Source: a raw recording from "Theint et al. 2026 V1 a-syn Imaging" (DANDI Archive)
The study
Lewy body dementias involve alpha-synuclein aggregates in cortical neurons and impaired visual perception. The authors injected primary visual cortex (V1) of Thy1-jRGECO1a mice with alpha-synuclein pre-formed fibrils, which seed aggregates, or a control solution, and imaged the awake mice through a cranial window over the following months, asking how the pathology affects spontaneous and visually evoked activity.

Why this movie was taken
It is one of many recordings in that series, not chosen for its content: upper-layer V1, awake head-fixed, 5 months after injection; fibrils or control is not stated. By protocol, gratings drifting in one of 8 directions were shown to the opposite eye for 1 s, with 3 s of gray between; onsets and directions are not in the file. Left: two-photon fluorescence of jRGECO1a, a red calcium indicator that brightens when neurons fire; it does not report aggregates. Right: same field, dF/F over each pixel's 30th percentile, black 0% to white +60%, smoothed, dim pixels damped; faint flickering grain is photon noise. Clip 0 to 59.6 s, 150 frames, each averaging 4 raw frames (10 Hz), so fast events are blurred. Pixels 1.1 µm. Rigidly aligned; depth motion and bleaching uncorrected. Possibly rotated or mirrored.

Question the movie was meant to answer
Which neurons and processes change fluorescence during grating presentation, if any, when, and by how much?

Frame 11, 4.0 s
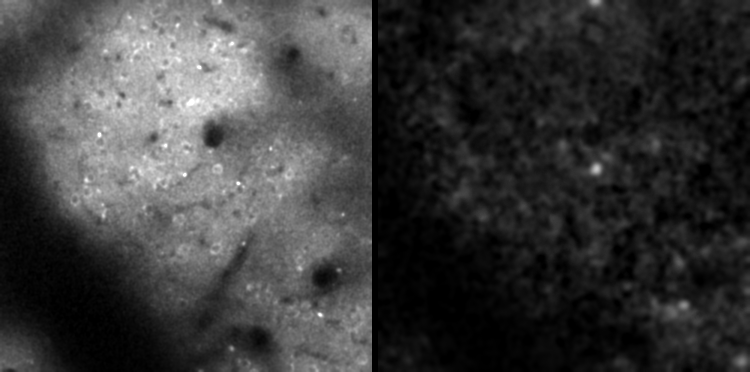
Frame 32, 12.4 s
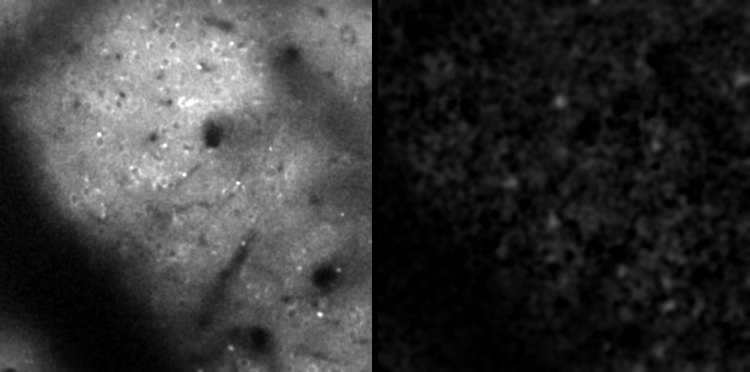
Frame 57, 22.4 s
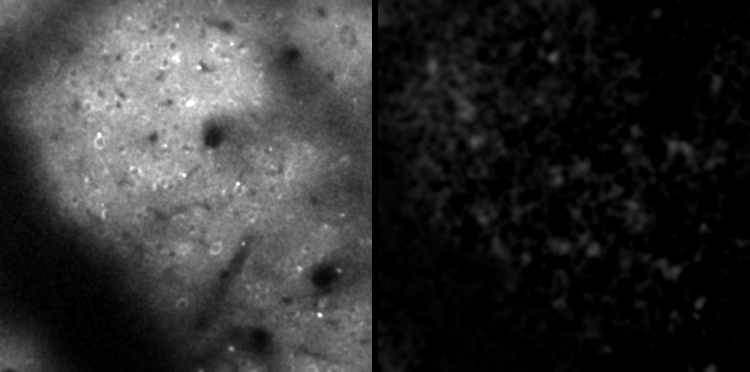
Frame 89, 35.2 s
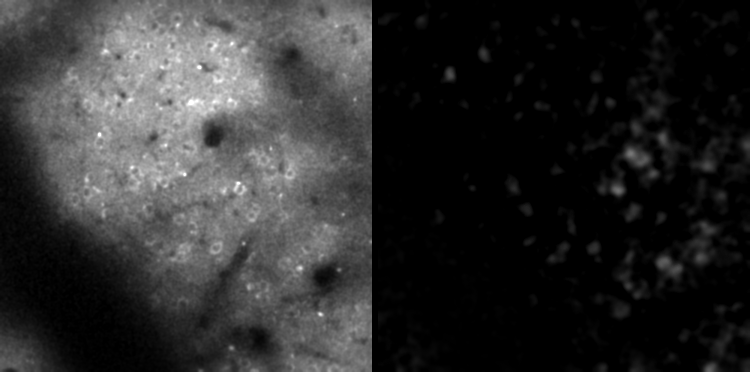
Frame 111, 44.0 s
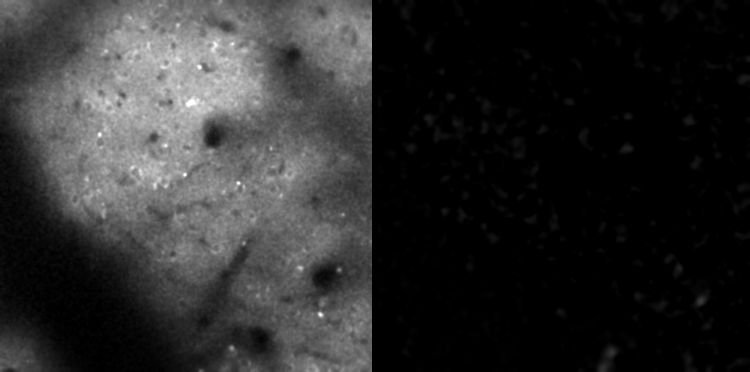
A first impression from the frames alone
The same set of sources responds at 10 s and again at 42 s, eight trials apart. Seen: the 10.0 and 42.4 s frames show the two compact sources at matching positions, at about 40-50% dF/F or more, over a weaker neuropil signal. In the frames between, they are not this strong together; the lower one appears more weakly near 22 s. Known: many V1 excitatory neurons are tuned, and the protocol uses 8 directions at 4 s per trial. Inference: a fixed direction order brings one tuned ensemble back every 32 s, so stimulus order can be partly recovered without a log. Only two repeats fit in this clip.

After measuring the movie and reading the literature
Grating responses repeat every eight trials
In four of five grating movies from mouse visual cortex, the pattern of responding sources comes back most strongly 32 seconds (eight trials) later, so in those recordings the eight directions were very probably shown in one fixed order.

What could not be tested comes first: there is no stimulus log, only 600 of 1500 raw frames are in the clip, and depth motion was judged only from brightness and sharpness. One of the five grating movies came out against the reading.

V1 neurons are tuned to the direction or orientation of a moving grating, so a cell should fire again whenever its preferred direction returns. The first reader saw two compact sources respond at 10 s and 42 s and proposed a fixed order with a 32 s cycle.

The observation holds for both sources. The lower rises 0.64 above its surround both times, the upper 0.34 and 0.36; their next separate events reach 0.33 and 0.10. The events lie 31.9 and 32.0 s apart. No saturation was found, and shift, brightness and sharpness explain little of the traces. The bent structure answers many trials and is not part of a special pair.

Two sources and two repeats are weak evidence, so I tested the population. The field brightens every 4.0 s. Across 200 sources, trials eight apart correlate at 0.21, those one to seven apart at -0.17 to 0.03; removing the named sources leaves 0.18. Five of seven trial pairs match. Without choosing any trial phase, 80 frames is the strongest of all lags from 15 to 110 in four of five grating movies, from three mice. In the spontaneous movie, processed identically, lag 80 ranks sixth and has no local peak, so averaging, baseline and excerpting do not create it.

My trial-shuffle test proved too lenient: the spontaneous movie passes p < 0.01 at four of ten phases, though with much smaller correlations. I therefore rest the case on the lag peak and its timing, not on those p-values. The main-movie effect sits in the evoked window and vanishes 1.2-2 s later. rec_16235800 is the weakest of the four, with 4 of 14 trials matched best at eight.

rec_16235733, the same mouse at eight months, shows no recurrence. Injected tuned signals of half the size seen elsewhere were recovered in every run, so this is a real negative: its tuned signal is weaker still, or its order differs.

Fixed order is an inference, about 93% for this movie. Ascending 45-degree steps are about even odds: two of five movies support them at p < 0.01, in a post hoc test.

The biology is ordinary. Ordered gratings with repeat reliability are published (PMC8397766), as is jRGECO1a tuning (PMC6181368). The source paper could not be opened and may state the order. What remains is practical: trials in such files can be partly aligned without a log, and direction may be confounded with stimulus history, which matters because predictability changes V1 gain (PMC9981605).

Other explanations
1. Focus or tissue motion tied to the stimulus: about 3%. It should recur every trial, not every eighth; regression strengthens the main-movie effect. Depth could be checked only through brightness and sharpness, so this is not fully excluded.
2. Chance match of two bright sources: about 2%. The two-source evidence alone is weak: sources selective for two trials show 13 at separation 8, equal to separation 3, in this movie. The population result without them, and three other movies, argue against chance.
3. Slow intrinsic or arousal rhythm near 32 s: about 2%. The peak sits at 80 frames in 4 grating movies from 3 mice; no such peak in one spontaneous movie, which is from another mouse.
4. Freshly random order in each cycle: under 2% for these four movies; it would not give one constant lag. It remains possible for rec_16235733.
5. Averaging, excerpting or baseline: about 1%. Four-frame averaging makes a trial exactly 10 frames but cannot create an 80-frame repeat; the 30th-percentile baseline is one constant per pixel; the spontaneous movie went through the same pipeline without the peak.
6. One arbitrary order replayed each cycle rather than ascending directions: open, and still a fixed order.

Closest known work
PMC8397766 (opened), the nearest: awake mouse V1 two-photon imaging with 12 grating directions presented in order in 30-degree steps, 8 repeats, with per-cell reliability across repeats. Same: ordered, periodic directions and recurring responses. Differs: order documented, GCaMP6s, 12 directions, 2 s + 4 s timing.
PMC6181368 (opened): Thy1-jRGECO1a V1 cells tuned to 8 grating directions. Differs: anesthetized; passages read do not concern trial order.
PMC9981605 (opened): random versus predictably rotating gratings in mouse V1; unexpected gratings raise gain. Differs: 30-degree orientation steps, GCaMP6f, no recovery of an undocumented order.
PMC10849505 (not opened, search opening only): learned sequence timing in mouse V1.
Left as new: only that the undocumented trial order of these particular files can be partly recovered.

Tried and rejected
Not possible: comparison with a stimulus log; folding all 1500 raw frames (only 600 are in the clip); a true depth measurement.
Against or weak: separations of two-trial-selective sources show no clear excess at 8 in the main movie, though 26 of 107 do in rec_16235785. The trial-shuffle p-value is anticonservative on the spontaneous movie (p < 0.01 in 4 of 10 phases; p 0.03 after nuisance regression), so the 1e-4 values are not used as proof. Lag-8 excess in the spontaneous movie is about 0.1 in a check, a baseline caused by drift; the main movie also shows 0.12-0.15 in phases before onset there, reduced to -0.05 to 0.06 by phases outside the response when detrended differently. In rec_16235800 lag 80 is the top lag but only second in prominence, and only 4 of 14 trials have their nearest match 8 away. rec_16235785 keeps a small excess (0.02-0.11) at most other phases.

